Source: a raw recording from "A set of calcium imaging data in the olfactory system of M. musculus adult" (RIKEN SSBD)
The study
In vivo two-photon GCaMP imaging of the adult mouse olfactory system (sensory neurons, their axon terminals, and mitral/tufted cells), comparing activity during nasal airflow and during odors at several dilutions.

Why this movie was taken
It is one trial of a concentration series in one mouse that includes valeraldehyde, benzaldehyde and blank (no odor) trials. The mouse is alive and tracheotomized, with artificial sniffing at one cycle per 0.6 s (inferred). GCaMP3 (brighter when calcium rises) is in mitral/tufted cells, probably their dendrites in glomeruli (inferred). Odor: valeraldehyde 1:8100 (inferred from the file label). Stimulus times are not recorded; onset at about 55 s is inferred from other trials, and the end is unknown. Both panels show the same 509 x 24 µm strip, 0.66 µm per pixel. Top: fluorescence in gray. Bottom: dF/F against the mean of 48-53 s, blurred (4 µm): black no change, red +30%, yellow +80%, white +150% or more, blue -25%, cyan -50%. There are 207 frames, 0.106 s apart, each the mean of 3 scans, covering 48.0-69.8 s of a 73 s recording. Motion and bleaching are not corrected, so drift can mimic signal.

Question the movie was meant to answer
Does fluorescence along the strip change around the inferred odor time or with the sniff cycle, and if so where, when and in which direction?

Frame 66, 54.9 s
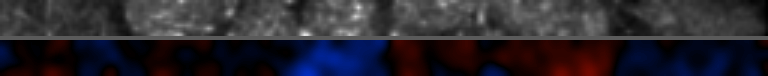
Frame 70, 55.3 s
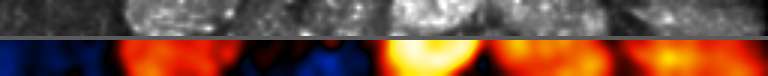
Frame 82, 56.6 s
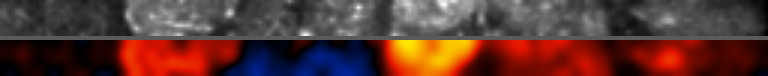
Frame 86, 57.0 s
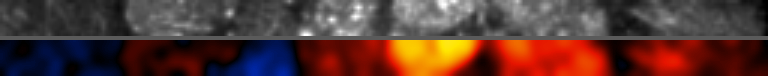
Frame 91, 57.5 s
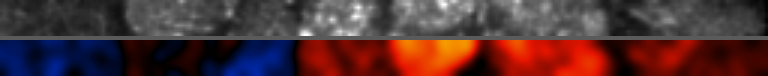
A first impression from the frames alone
The late recruitment of the large glomerulus may be a missed sniff phase rather than weak drive. The pair jumps at 55.0 s while the large glomerulus rises only from about 55.2-55.3 s and peaks at 55.5 s, so it looks slow. Its airflow peaks fall at about 53.7, 54.3 and 54.9 s on the 0.6 s cycle, so 55.5 s is its normal next phase, slightly ahead of the neighbour's second peak at 55.6 s. It keeps that lead at 56.7 and 57.3 s. Odor may have reached the epithelium after this glomerulus's early window in the first sniff, making it wait one cycle (inference). Its due rise at 54.9 s is also absent, so a short early suppression is a rival idea. If right, onset order in such recordings partly reports stimulus phase, not receptor sensitivity.

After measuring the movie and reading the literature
A glomerulus skips one beat as odor arrives
One patch of the mouse smell-processing brain brightens with every artificial sniff, and when odor arrives its next due brightening clearly goes missing in 2 of 4 odor trials (less surely in a third, not demonstrably in the fourth, and not in the one blank) before it is excited about 0.3 seconds after the strongest patch, so it does not look like a patch that odor simply reached too late.

What is missing comes first. The idea that the large glomerulus missed its sniff phase needs odor arriving at different pump phases, and these files do not offer that: the strong glomerulus starts at nearly the same pump phase in all 4 odor trials. There is one mouse, one trial per condition, and no direct measure of inhibition.

The observation itself stands. Each glomerulus in the strip brightens once per 0.6 s sniff at its own phase. When valeraldehyde arrives, strong and neighbour rise at 54.95-55.00 s; the large one rises at 55.27 s and peaks at 55.51 s, near its next due phase.

The explanation fits less well. Had odor come too late, the beat due at 54.96 s should look normal. It was predicted at 11% and measured at -2%, lower than all 23 separate pre-odor beats and all 29 blank beats. The loss is equally clear with benzaldehyde 1:300, probable at 1:900 (1 of 29 blank beats is lower), and not shown at 1:100, where the expected beat was tiny. So 2 of 4 are clear and a third likely. The blank keeps its beat.

In all 4 odor trials the glomerulus's first rise follows strong by 0.27-0.33 s, with no ordered effect of dilution, although the benzaldehyde bumps are small and one third of the glomerulus lacks one at 1:300. The neighbour is a useful comparison: it is first with valeraldehyde, but about a cycle late in all 3 benzaldehyde trials. Airflow phase alone therefore does not set the order.

Several results count against a local suppression. In the valeraldehyde trial the bright glomerulus dips too, by 11%, within the blank's range. The part of the large glomerulus nearest the bright mid one keeps its beat in two benzaldehyde trials. Frame averaging and smoothing could blur timing but not delete a single beat, and cross-talk from strong fails because the large glomerulus rises while strong is still bright. In-plane motion was negligible; focus shift was not measured.

I favour brief early suppression followed by later excitation, at about 55%. The lost beat is seen; inhibition is inferred, and an effect on the sensory neurons would look alike. The nearest paper opened, PMC12236928, already describes early excitation followed by lateral inhibition of later glomeruli. What may be new is only the readout: an airflow beat that skips when odor arrives, in one glomerulus. The likely source paper could not be read. Repeated trials with recorded valve and pump times would settle it.

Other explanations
1. Missed sniff phase (first reader), about 18%. For: with valeraldehyde the first peak falls near the next airflow phase (55.51 against 55.56 s), and airflow order matches odor order. Against: the window said to be missed is itself altered in 2-3 of 4 trials. Strong's onset sits at nearly the same pump phase in 4 of 4 (0.11, 0.18, 0.16, 0.18 s before the bright glomerulus's due peak) although pump phase against the recording clock takes two values about 0.25 s apart: odor is taken in by the inhalation or triggered on it. With benzaldehyde large runs 0.19-0.23 s ahead of its airflow phase, so that phase is no strict gate.
2. Odor acting at the sensory neurons (antagonism, or an odor drive at a later phase replacing the airflow drive), about 13%. Would also remove a beat; not excluded.
3. Weak drive alone, about 10%. For: small first bumps in benzaldehyde. Against: 97% response to valeraldehyde; lag not ordered by dilution; predicts an intact airflow beat.
4. Imaging or processing artefact, about 4%. Averaging 3 scans into 0.106 s frames and smoothing blur timing but cannot delete one beat while keeping earlier ones. Spread from bright neighbours would add signal. A negative cross-talk from strong fails because large rises above prediction while strong is still at 127-170%. No global dimming in benzaldehyde (far glomerulus near 0 in Bz300 and Bz900), but in Var8100 most blocks left of strong dip, and z-motion was not measured.

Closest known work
Nearest: PMC12236928 (opened in part). Same: early glomeruli give a short excitatory window in mitral/tufted cells, then odor-evoked lateral inhibition; cells of later glomeruli are mostly inhibited early; ranks swap between methyl valerate and benzaldehyde. Differs: optogenetic probing; the passages read do not describe loss of an existing airflow beat. What is left as new is only that readout, in one glomerulus.
PMC6397951 (opened in part): glomerulus-specific onset latency within about 150 ms; juxtaglomerular cells, odor timed to respiration.
PMC5179112 (opened in part): mitral/tufted responses depend on respiratory phase, a precedent for the reader's gating; light stimulation and spikes.
PMC7378796 (opened in part): sniff-locking of sensory and projection neurons; no odor-onset beat loss in passages read.
PMC6597857 (opened in part): single artificial inhalations, latency diversity, some suppression.
PMC3610170 (opened in part): responses predicted by summed sniff-triggered averages.

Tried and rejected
- Onset order against pump phase: untestable, since strong starts at nearly the same pump phase in 4 of 4 odor trials.
- Earlier overlapping nulls (44 pre-odor and 109 blank windows) put three trials beyond all windows; replaced by separate beats, where one blank beat is lower than Bz900.
- A check score of the last beat (-20.2%): contaminated by the odor rise.
- Bz100 as support for a missing beat: withdrawn.
- Neighbour dips in benzaldehyde (-8.5, -12.4, -10.7%): 0/24 pre-odor beats as low, but 2/29, 0/29 and 2/29 blank beats, so supporting only.
- Right glomerulus dips in benzaldehyde: 1/24 pre-odor and 4-7/29 blank beats as low; not used.
- Bright glomerulus in benzaldehyde: beats raised (+2.6 to +10.6%), no dip.
- Far glomerulus: later fall only, not a simultaneous dip.

